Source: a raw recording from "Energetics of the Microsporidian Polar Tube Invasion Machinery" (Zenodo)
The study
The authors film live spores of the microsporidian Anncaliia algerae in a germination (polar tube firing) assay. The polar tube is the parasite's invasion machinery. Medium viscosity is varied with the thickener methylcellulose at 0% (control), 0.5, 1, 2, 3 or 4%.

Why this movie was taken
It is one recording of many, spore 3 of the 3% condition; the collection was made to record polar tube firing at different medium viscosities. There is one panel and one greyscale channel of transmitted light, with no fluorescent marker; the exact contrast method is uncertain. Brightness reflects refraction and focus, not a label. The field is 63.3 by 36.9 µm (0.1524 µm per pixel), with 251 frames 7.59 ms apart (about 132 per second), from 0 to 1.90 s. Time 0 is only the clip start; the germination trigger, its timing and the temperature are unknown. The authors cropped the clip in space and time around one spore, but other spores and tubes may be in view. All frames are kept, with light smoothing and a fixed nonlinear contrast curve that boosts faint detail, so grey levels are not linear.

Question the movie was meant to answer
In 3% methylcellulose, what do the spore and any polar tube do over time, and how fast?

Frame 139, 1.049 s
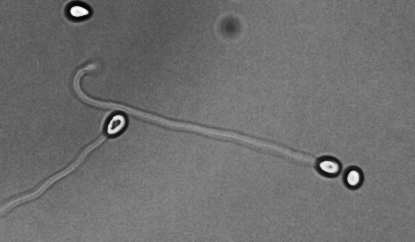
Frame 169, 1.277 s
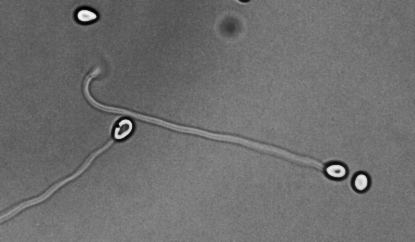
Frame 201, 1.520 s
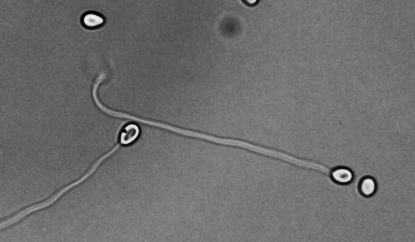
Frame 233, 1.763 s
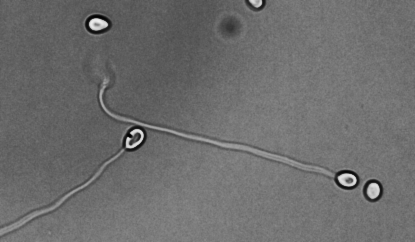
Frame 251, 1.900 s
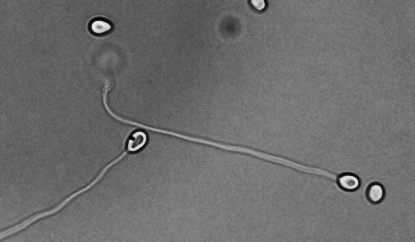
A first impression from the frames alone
The probable cargo droplet appears within about 20 ms after a pause of about 1.5 s, and its apparent size seems too large for the spore's contents. Seen: a round body with a bright centre and dark ring 4-5 µm across appears in place in the last three frames. Inference: a sphere that wide would hold more than a spore whose dark outline is itself only about 4 µm long, and filling it through a thin tube in a few frames would need very fast flow. Defocus must enlarge it, and cargo was probably already waiting near the tip, with a membrane inflating on exit rather than a long column arriving. The gating step may therefore be opening at the tip rather than transit along the tube.

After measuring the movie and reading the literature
Parasite's cargo droplet pops out, as already known
A blurred round body does appear abruptly at the end of the parasite's fired tube in the last frames, but this delayed release is already published, its seemingly impossible size comes from blur, and in three of four comparable recordings the tube itself fades as the droplet forms, which suggests it was full and emptied.

What cannot be tested comes first: nothing in these movies labels the cargo, the main clip ends two or three frames after onset, and no measurement separates a gate at the tube tip from a push by the spore.

A microsporidian infects by firing a long thin tube and passing its living contents through it. Here fast firing ends by about 0.3 s (45.9 um of tube), and a round body appears at the blurred tube end near 1.89 s. It is real: the drift-corrected signal is 9.3, 15.3, 17.4 in frames 249-251, against 3.4 +/- 1.8 before and a blank SD of 1.9, maximum 6.9. Frame 249 is marginal. It forms where the tube end already lay. The same abrupt emergence occurs in 4 of 5 other movies; the fifth ends without a clear droplet.

Two parts of the description weaken. The tube creeps to about 52 um by 0.9 s and then its tip is too blurred to follow, so a 1.5 s standstill is not shown. The 4-5 um width is a faint defocus ring, exaggerated by the contrast curve. In the one in-focus droplet the core reaches 1.6 um and the outer edge 3.05 um, a range of volumes that includes the published spore volume of 8.8 um3. No excess is demonstrated, though the range is too wide to exclude one.

I then tested whether only the tip changes. In 3 of 4 droplet movies the tube itself fades after the droplet starts: 72 to 55, 38.5 to 19.5 and 42 to 22.5, while spores hold steady to about 4%. The movie without a droplet does not fade. Against this: the fourth movie's tube brightened before dimming; one of the three was already fading slowly and later partly recovered; one shifts at the end; and the main movie shows only a small drop, continuing its existing decline. The inference is that tubes are full before release and empty as the droplet fills. Movement of the tube in depth remains possible. This supports the reader's idea that cargo waits inside, but counts against inflation at the tip alone.

The sequence is published for this species: extension, static phase of 790 +/- 360 ms, circular cargo at the tip, with nuclei pausing and then expelled. The source authors propose spore buckling or bubble formation. A filled tube followed by an empty, narrower one is known by cryo-ET in another species.

Verdict: ordinary cargo release, caught late and out of focus. The size argument fails; the tip gate is untested. What may be left is the live timing of tube fading, on three movies.

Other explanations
1) Real volume larger than spore contents: about 3%. For: ring wider than the spore outline. Against: it is a defocus ring; the in-focus droplet is compatible with spore volume.
2) Gate opening at the tip, with cargo already waiting in the tube: about 30% as contributing mechanism; NOT TESTED. For: abrupt onset after a delay, and in 2 of 3 fading movies (0% spore 3, 0.5% spore 1) the tube stays near full contrast until 3-7 frames after the droplet starts, so it was filled beforehand. Against: published nuclei pause mid-tube, and the authors place the drive in the spore (buckling or bubble). A spore-side trigger would look the same here.
3) Tip membrane inflating with no movement of tube contents: about 7%. For: tip polaroplast bubble in Nosema bombycis. Against: tube fading in 3 of 4 droplet movies.
4) Drifting particle: about 2%. Against: it forms in place at the tip.
5) Tube end turning along the optical axis, not a droplet: about 5%, since only 2-3 frames exist. Against: onset matches f225-228 of 3% spore 1, which becomes a clear sphere.
For the fading itself: tube moving in depth as it slackens. Partly open: in 0.5% spore 1 the spores and tube shift at the end and a neighbouring-region measure fell 15.8 to 10.8 (contents of that box not identified). In 0% spore 3 an adjacent spore and debris stay equally sharp, but they do not fix the tube's own depth.

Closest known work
Nearest: PMC7526891 (opened), same species. Same: elongation, static phase of 790 +/- 360 ms, circular cargo expelled at the tip, about 1.6 s in total; nuclei pause in 7 of 7 movies; the tube's wave amplitude falls as cargo emerges. Different: delay here about 1.6 s after fast firing, in 3% methylcellulose, n = 1; tube contrast not reported in passages read.
PMC10942582 (opened): pause then abrupt expulsion, with a spore-side cause, not a tip gate.
PMC10865828 (opened), Nosema bombycis: polaroplast expands as a bubble at the tip; stained or EM samples, another species.
PMC10931468 (opened), Vairimorpha necatrix: cargo-filled tube, then an empty tube of reduced diameter, by cryo-ET. It predicts the fading; what is left is following it live in A. algerae.
PMC7021473 (abstract only): N. bombycis sporoplasms 3.64 +/- 0.41 um wide.

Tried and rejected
A check ring fit (about 8 um) reached a neighbouring spore: rejected. A check blank control overlapped spores: replaced in a check. A check in-focus sector fit failed on saturated cores. A check tube traces for 3% spore 1 and 0.5% spore 1 lost the moving tube; a check retraced every frame, with blank floors 2-6 for five movies. For 3% spore 5 the blank box was contaminated (floor 33), so only its flat time course (47-50; 47-51) is used. Frame differences were insensitive. PROCESSING: clipping by the authors truncates the main event; light smoothing cannot create a droplet in 2 frames; the asinh curve exaggerates faint rings and distorts contrast ratios, so percentages of fading are not amounts of material. 0% spore 3 was digitally straightened. The single-plane projection hides depth and foreshortens coiled tips.

